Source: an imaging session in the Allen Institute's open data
# The deep neurons that fire when visual cortex pauses

When this mouse sat still in front of an unchanging screen, the middle layer of its primary visual cortex fell nearly silent about once every two seconds. More than nine in ten recorded neurons became less active during these pauses. A small group did the opposite. Twenty-three cells, lying 400 µm deep in two separate visual areas, nearly quadrupled their rate of calcium events, building up over the first few tenths of a second and stopping as their neighbours resumed. In one area they were lined up in a narrow band.

Neurons active during cortical silence are known, chiefly as very rare cells of layer 6 recorded in sleep. These lie higher, make up about 4% of the cells at their depth, and oppose the population only under some conditions. The session was designed to find something else, a signal of mismatch between running and seeing, and showed little of it.

## The tissue and the experiment

The mouse was a 16-week-old male, head-fixed on a running disc. It expressed the calcium indicator jGCaMP8s, concentrated in cell bodies, in excitatory and inhibitory neurons alike. Two-photon imaging followed 2,253 neurons for 72 minutes at 9.5 frames per second, in primary visual cortex (V1) and the neighbouring lateromedial area (LM).

Each area was sampled at 50, 150, 300 and 400 µm. In V1 these depths probably correspond to layers 1, 2/3, 4 and upper 5. Cell bodies were small and crowded at 300 µm (13 µm across) and larger at 400 µm (16 µm). Activity is given either as the percentage change in fluorescence (ΔF/F) or as calcium events, which reflect firing but are not counted spikes.

For 26 minutes the disc controlled the drift of a striped pattern, or grating. Now and then, for 0.35 s, the grating halted, vanished, or turned by 45° or 90° and drifted by itself. Other blocks showed flashed gratings, a replay of prerecorded drift, a noise movie and small patches. The mouse ran for only 24% of the coupled block, and whenever it stopped, the picture stopped too. That left 14 minutes of rest before a motionless screen, away from any visible event. Unless stated otherwise, "rest" means these minutes.

The cortex was otherwise ordinary. Of all cells, 81% distinguished among grating directions, 70% had a mappable receptive field, and 92% responded repeatably to the movie. Responses to a turned grating reached half their peak in about 0.1 s.

## Resting cortex runs in stops and starts

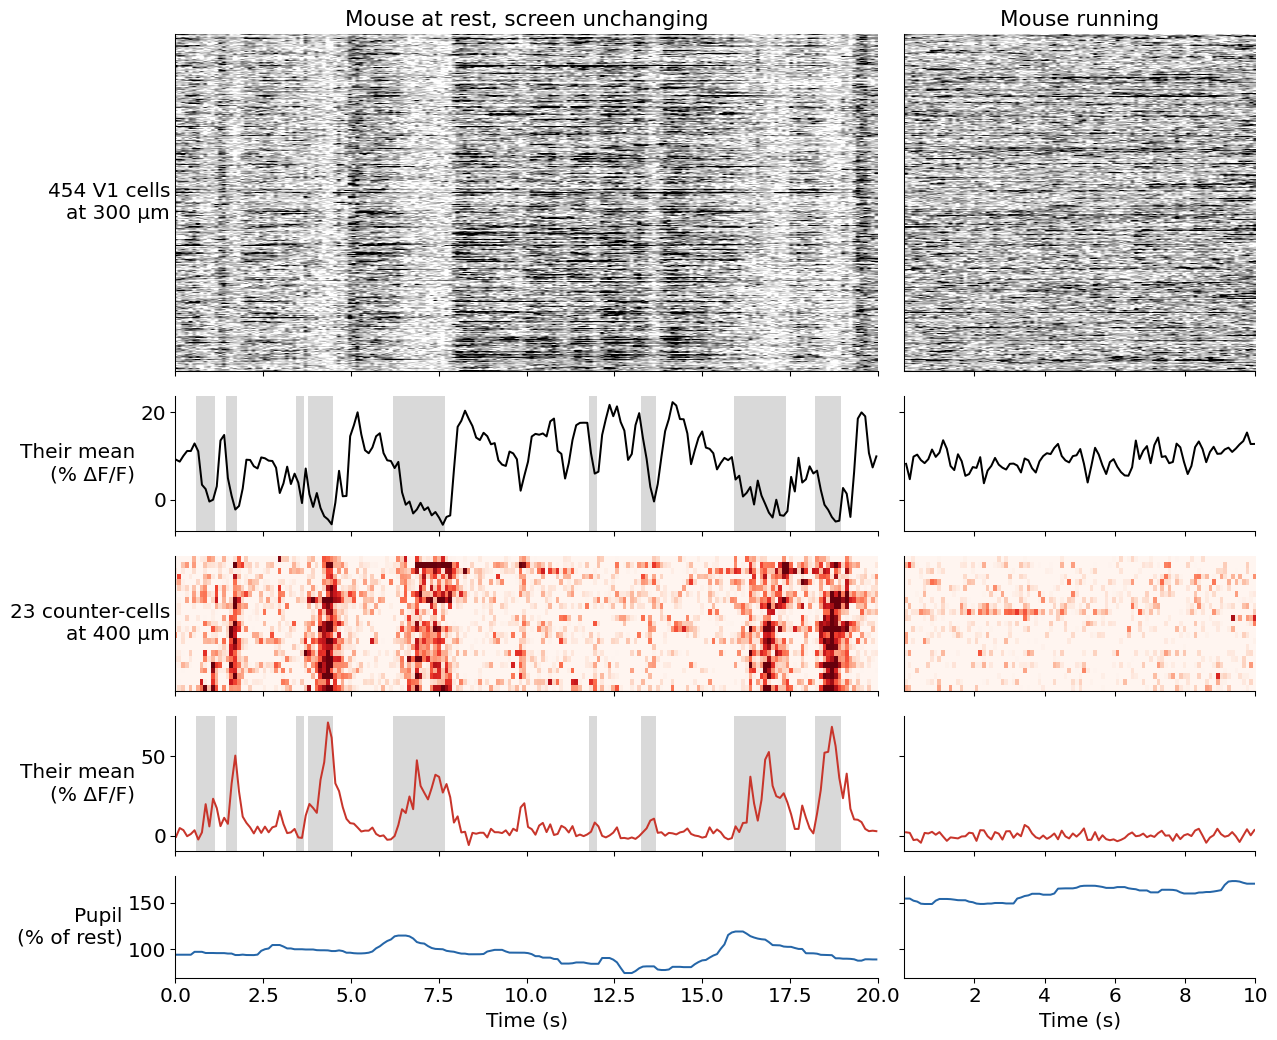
*An especially clear stretch of rest, and a stretch of running. Each row is a cell, and darker means more active. Grey bars mark lulls.*

**The middle layer of V1 spent a quarter of rest in near silence.** I call it a lull when the share of active cells at 300 µm stays below half its resting average for at least 0.2 s. V1 had 34 lulls a minute, filling 24% of the time. The median lasted 0.3 s and the longest 2.1 s. The same cells, shifted in time to make them independent, produced none.

The silence reached through the depth of V1, though unevenly. Event rates fell by 81% at 300 µm, where lulls were defined, by 72% at 150 µm, and by about half at 50 and 400 µm. LM paused less, for 11% of the time, and seldom alone: 79% of its lull time fell within a V1 lull. Longer lulls ended in stronger rebounds. At 150 µm in V1, 5.2% of cells were active per frame just after the shortest lulls and 7.9% after those lasting 0.8 s or more.

This shared stopping and starting had little to do with what cells liked to see. Within planes at 150 to 400 µm, similarity of direction tuning predicted co-activity at rest only weakly (correlations of 0.07 to 0.15). The layers differed more in how they shared the work. A typical cell at 150 µm produced about 0.3 events per second, and the busiest tenth supplied 36 to 40% of the activity. At 300 µm the rate was 0.9 to 1.0 per second, and the busiest tenth supplied a quarter.

Large, slow fluctuations are a known feature of quiet wakefulness (reviewed by Poulet and Crochet, 2019). The lulls are probably brief collapses of the excitation that cortex and thalamus supply to each other, waking relatives of the "down states" of sleep. Without electrical recordings, that identity is an inference.

**Lulls tracked arousal from second to second.** They filled 37% of the time when the pupil was about to constrict fastest, and 9% when it was about to dilate fastest. The pupil's slowly varying size mattered much less: lulls took up 20 to 29% of the time across its resting range. Detectable eye movements did not start them, since 8% of lulls began near one, against 10% by chance.

Running widened the pupil by half and cut lulls to 2% of the time. In the coupled block, it steadied the middle layer of V1 more than it excited it. Mean activity there barely moved, from 7.9% to 8.7% ΔF/F, while the average correlation between cells fell from 0.077 to 0.014. The moving picture was not the cause, because lulls still filled 29% of the time when the stationary mouse watched replayed drift.

Other work links rapid dilations to noradrenaline release in cortex, and the sustained dilation of running to acetylcholine (Reimer and colleagues, 2016). Dips in these transmitters could be what lets the network lapse.

## A few deep cells work in the gaps

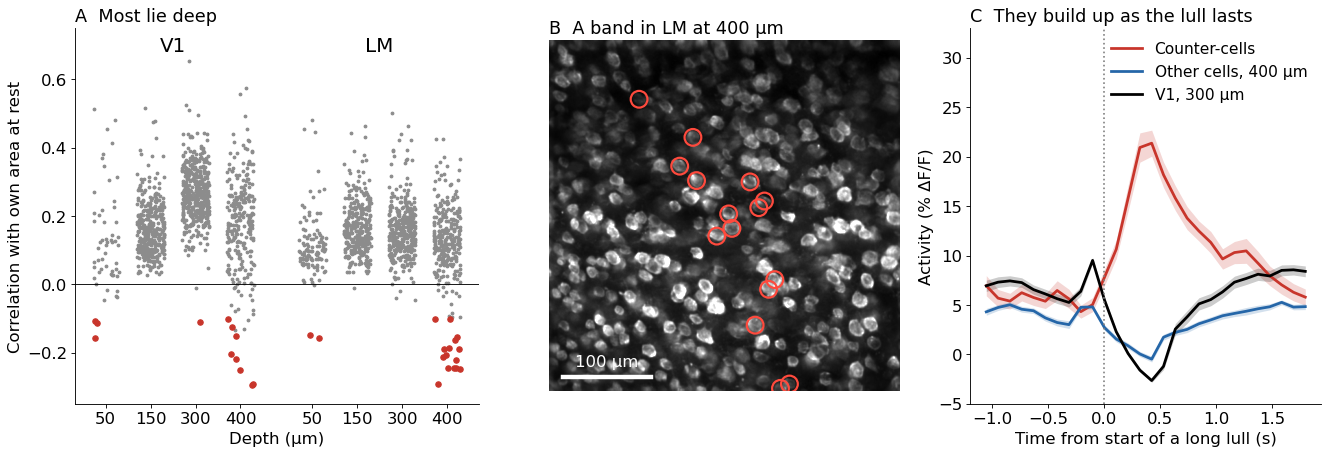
*A: each dot is a cell, and red cells oppose their area. B: the 15 such cells in the deepest LM plane. C: average activity around 133 lulls lasting at least half a second. Shading is the standard error.*

**Cells that opposed the population lay deep or near the surface, and almost never between.** At rest, 97% of neurons were positively correlated with the rest of their area. Twenty-nine had a correlation below −0.1 and were also negatively correlated in their uncorrected fluorescence. Time-shifted traces never reached that threshold. They included 23 of the 563 cells at 400 µm (4%) and a similar share, five of 167, at 50 µm, but only one of the 1,523 cells at 150 and 300 µm. I call the deep 23, eight in V1 and fifteen in LM, counter-cells. They form the tail of a distribution, so the exact count depends on the threshold.

Counter-cells produced 2.0 events per second during lulls and 0.54 between them. The other cells in the deep V1 plane went the opposite way, with 0.42 during lulls and 0.91 between. In long lulls the counter-cells climbed from about 0.8 events per second beforehand to nearly 3 within 0.2 to 0.3 s. They were back at 0.7 in the first frame after the lull. The imaging is too slow to say which side moved first.

They also acted together. Pairs in LM had a median correlation of 0.40, against 0.02 for ordinary pairs in that plane, and the figure was still 0.36 for cells more than 100 µm apart. Even pairs split between V1 and LM reached 0.18. Two of the superficial cells in LM followed the deep LM group closely (about 0.6). Neither lay directly above a counter-cell, as a leak of signal between planes would require.

The opposition was not a product of subtracting background light, because each cell brightened while the tissue around it dimmed. Nor was it a lucky selection. Every deep cell picked out from one half of the rest period was more active during lulls in the other half. At least 22 of the 23 stayed negatively correlated in each of nine bouts of rest, with the stripes parked in different positions.

The simplest mechanism is release from inhibition. An active network would hold these cells down through its interneurons, and a lull would let their own excitability, or an input from elsewhere, take over. The gradual climb would fit the fading of a slow inhibition.

**In LM the counter-cells formed a band.** All 15 lay within a strip about 85 µm wide and 370 µm long, where they made up 23% of the cells. Three borderline cells would widen it to 130 µm. None of 20,000 random sets of 15 cells was so narrowly arranged. The eight in V1 showed no such order.

The band could be a true stripe in the cortical sheet. I think it more likely that the imaging plane cut a thin sublayer at a slant. From one side of the field to the other, across the band, cell bodies grew from about 13 to 16 µm and resting activity fell from 9% to 2% ΔF/F. That is much like the change from 300 to 400 µm in V1. If so, counter-cells occupy a narrow tier in upper layer 5, and a plane slightly higher or lower could miss them.

The LM group also had an unusual view of the world. Thirteen had mappable receptive fields, and these lay a median of 29° from the position predicted by the local map, against 14° for their neighbours. Seven were displaced far downward, to a region where patches did little to the surrounding cells. They may receive input from a distant part of the map. The three mappable counter-cells in V1 showed no such displacement.

## The opposition is strongest before a quiet screen

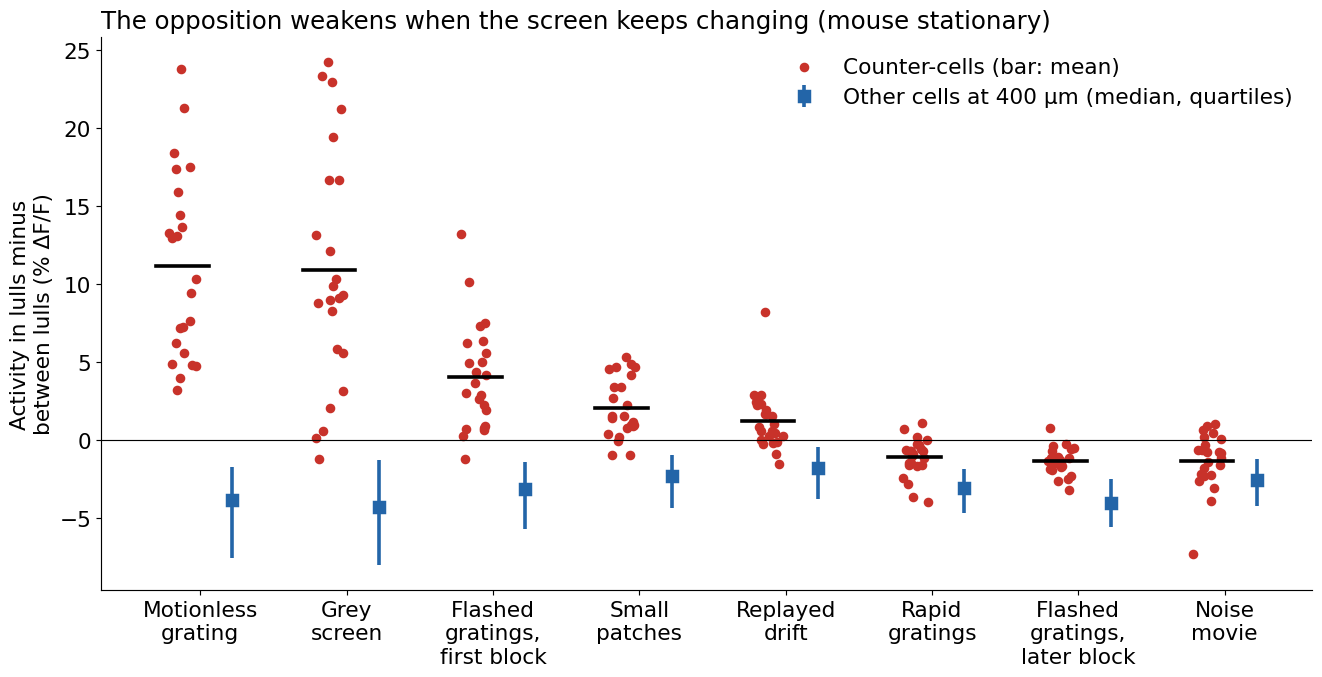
*Points above zero are cells that are more active during V1 lulls than between them. The mouse was stationary in every condition.*

**Continuing visual stimulation weakened or removed the opposition, although lulls persisted.** Before the motionless grating, counter-cells were on average 11 percentage points of ΔF/F more active in lulls than between them. They showed the same 11 points in about 70 s of grey gaps between gratings in a later block, where 22 of the 23 kept their sign. They therefore need no stripes.

With small flickering patches the difference shrank to 2 points, and with replayed drift to 1. With rapid grating sequences, the movie and the later of two blocks of flashed gratings, it reversed to about −1. Only one to six of the cells then favoured lulls. This was not simply because lulls were too short. At the same point in long lulls, counter-cells reached 22% ΔF/F before the motionless grating, but only 2 to 5% with replayed drift or these three stimuli. Slow drift of the recording is also unlikely, because the grey gaps came between blocks in which the opposition was weak or absent.

The screen was not the whole story. The same flashed gratings opened the session, and in the 70 s that the mouse then spent still, 22 of the 23 cells did favour lulls, by 4 points on average. In long lulls they reached 15% ΔF/F. The mouse had just been running and its pupil was wider, so arousal or the freshness of the stimulus may also matter.

Counter-cells were themselves visual neurons: 22 of the 23 distinguished among grating directions, and 20 responded repeatably to the movie. In the coupled block, running nearly silenced them, from 5.9% to 0.7% ΔF/F. During the movie it did not. There they averaged 6% in running and 3% in stillness, although most of the running fell in the first showing, when they were more active anyway.

So silence in the surrounding cortex is not enough to switch these cells on. One possibility is that ongoing visual input sustains inhibition onto them even while most other cells pause. Another is that lulls under stimulation are a different kind of event that looks the same in calcium.

## What brief surprises did

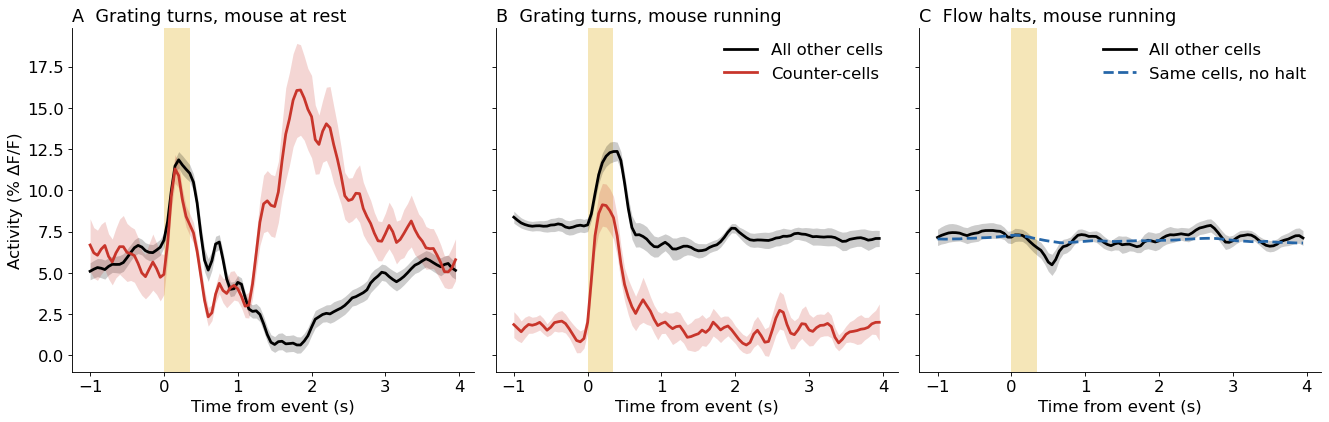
*The yellow bar marks the event. A: 46 turns at rest. B: 21 turns during running. C: 15 halts of visual flow, compared with moments of similar running and flow. Shading is the standard error.*

**A third of a second of turned grating disturbed resting cortex for about three seconds.** The population first rose from 5.8% to 12% ΔF/F. It then sank in ripples to 0.6%, almost two seconds after the turn began. Between one and two seconds, lulls filled 61% of the time, against 21% beforehand. Counter-cells responded twice, once with everyone else and then more strongly in the trough, where they reached 16%. Their largest response to the stimulus thus came a second and a half after it had ended.

During running the first response was about as large, but lulls filled only 8% of the same later window and the counter-cells had no second peak. After the grating vanished at rest, lulls increased less (40%, against 30% before), though counter-cells again rose late, to 14%. Turns that interrupted replayed drift left a shallow dip, with no extra lulls (33% against 32%) and no second peak. The pupil showed no reliable change. The deep trough seems to need both a resting animal and a sudden stimulus against a still scene.

Fluctuations at about 3 to 4.5 Hz roughly doubled in power in the middle layer of LM after turns at rest. Visually triggered bouts of a rhythm near 5 Hz are known in awake mouse visual cortex, and a turn may set off such a bout in the loop between cortex and thalamus. The frame rate here is too low to establish the true frequency.

Running did not protect against every silence. About 0.2 s after a flashed grating ended, V1 was in a lull on 62% of running trials, against 4% when the flash had been omitted. The stationary mouse gave 58%, against 32%. This short lull survived running best in the regular, mixed series of flashes. When a single grating was repeated at irregular intervals, it followed only 18% of flashes during running, but still 58% in the stationary mouse.

**Halting the visual flow produced no clear error signal.** Earlier studies found V1 neurons that fire when flow stops during running. These have been read as prediction errors (Keller and colleagues, 2012) or as ordinary visual preferences amplified by running (Muzzu and Saleem, 2021).

Here only 15 of the 35 halts interrupted real flow. They excited 3.9% of cells, within the range found at comparable moments without a halt. At 150 µm, where such cells would be most expected, the figure was 3.5%. The same number of turns during running excited about 30%, so a widespread response would have been seen. The population instead dipped by nearly two points of ΔF/F, around the time the picture jumped back into motion.

Turns at rest did leave the population two to three times as active as the same gratings did in an ordinary mixed series. Release from adaptation could explain that, since the turned grating was rare and the series was relentless. The negative result for halts is also limited. They were short and few, and the mouse ran slowly, at about 7 cm/s. This was the protocol's first session, and the animal may have had little chance to learn the coupling.

## What the counter-cells might be

Senzai and colleagues (2019) found five neurons in four mice that fired during the down states of sleep in V1. All lay in layer 6, were anticorrelated with other cells in waking too, and were suppressed by light flashes. Valero and colleagues (2021) identified down-state-active cells as a rare kind of neurogliaform interneuron, found mostly in layer 6.

The counter-cells share the anticorrelation but differ in other ways. They are shallower, locally common, excited by visual stimuli, and able to join the majority. They could be a related inhibitory type, especially since a few similar cells lay in or near layer 1, where neurons are inhibitory. My guess is that the deep ones are instead a subset of layer 5 pyramidal cells under unusually strong inhibition from the local network. The indicator labelled both classes, and their cell bodies were not reliably different in size from their neighbours', so this session cannot decide. Nor can it show whether they help to maintain a lull, help to end it, or merely follow it.

What it does show, in one mouse, is that a pause in visual cortex is not a pause for every cell. While most of their neighbours quietened, a small deep group spanning two areas was strongly and jointly active. If those cells project out of the cortex, their targets would receive a signal just when the rest of visual cortex is at its quietest.

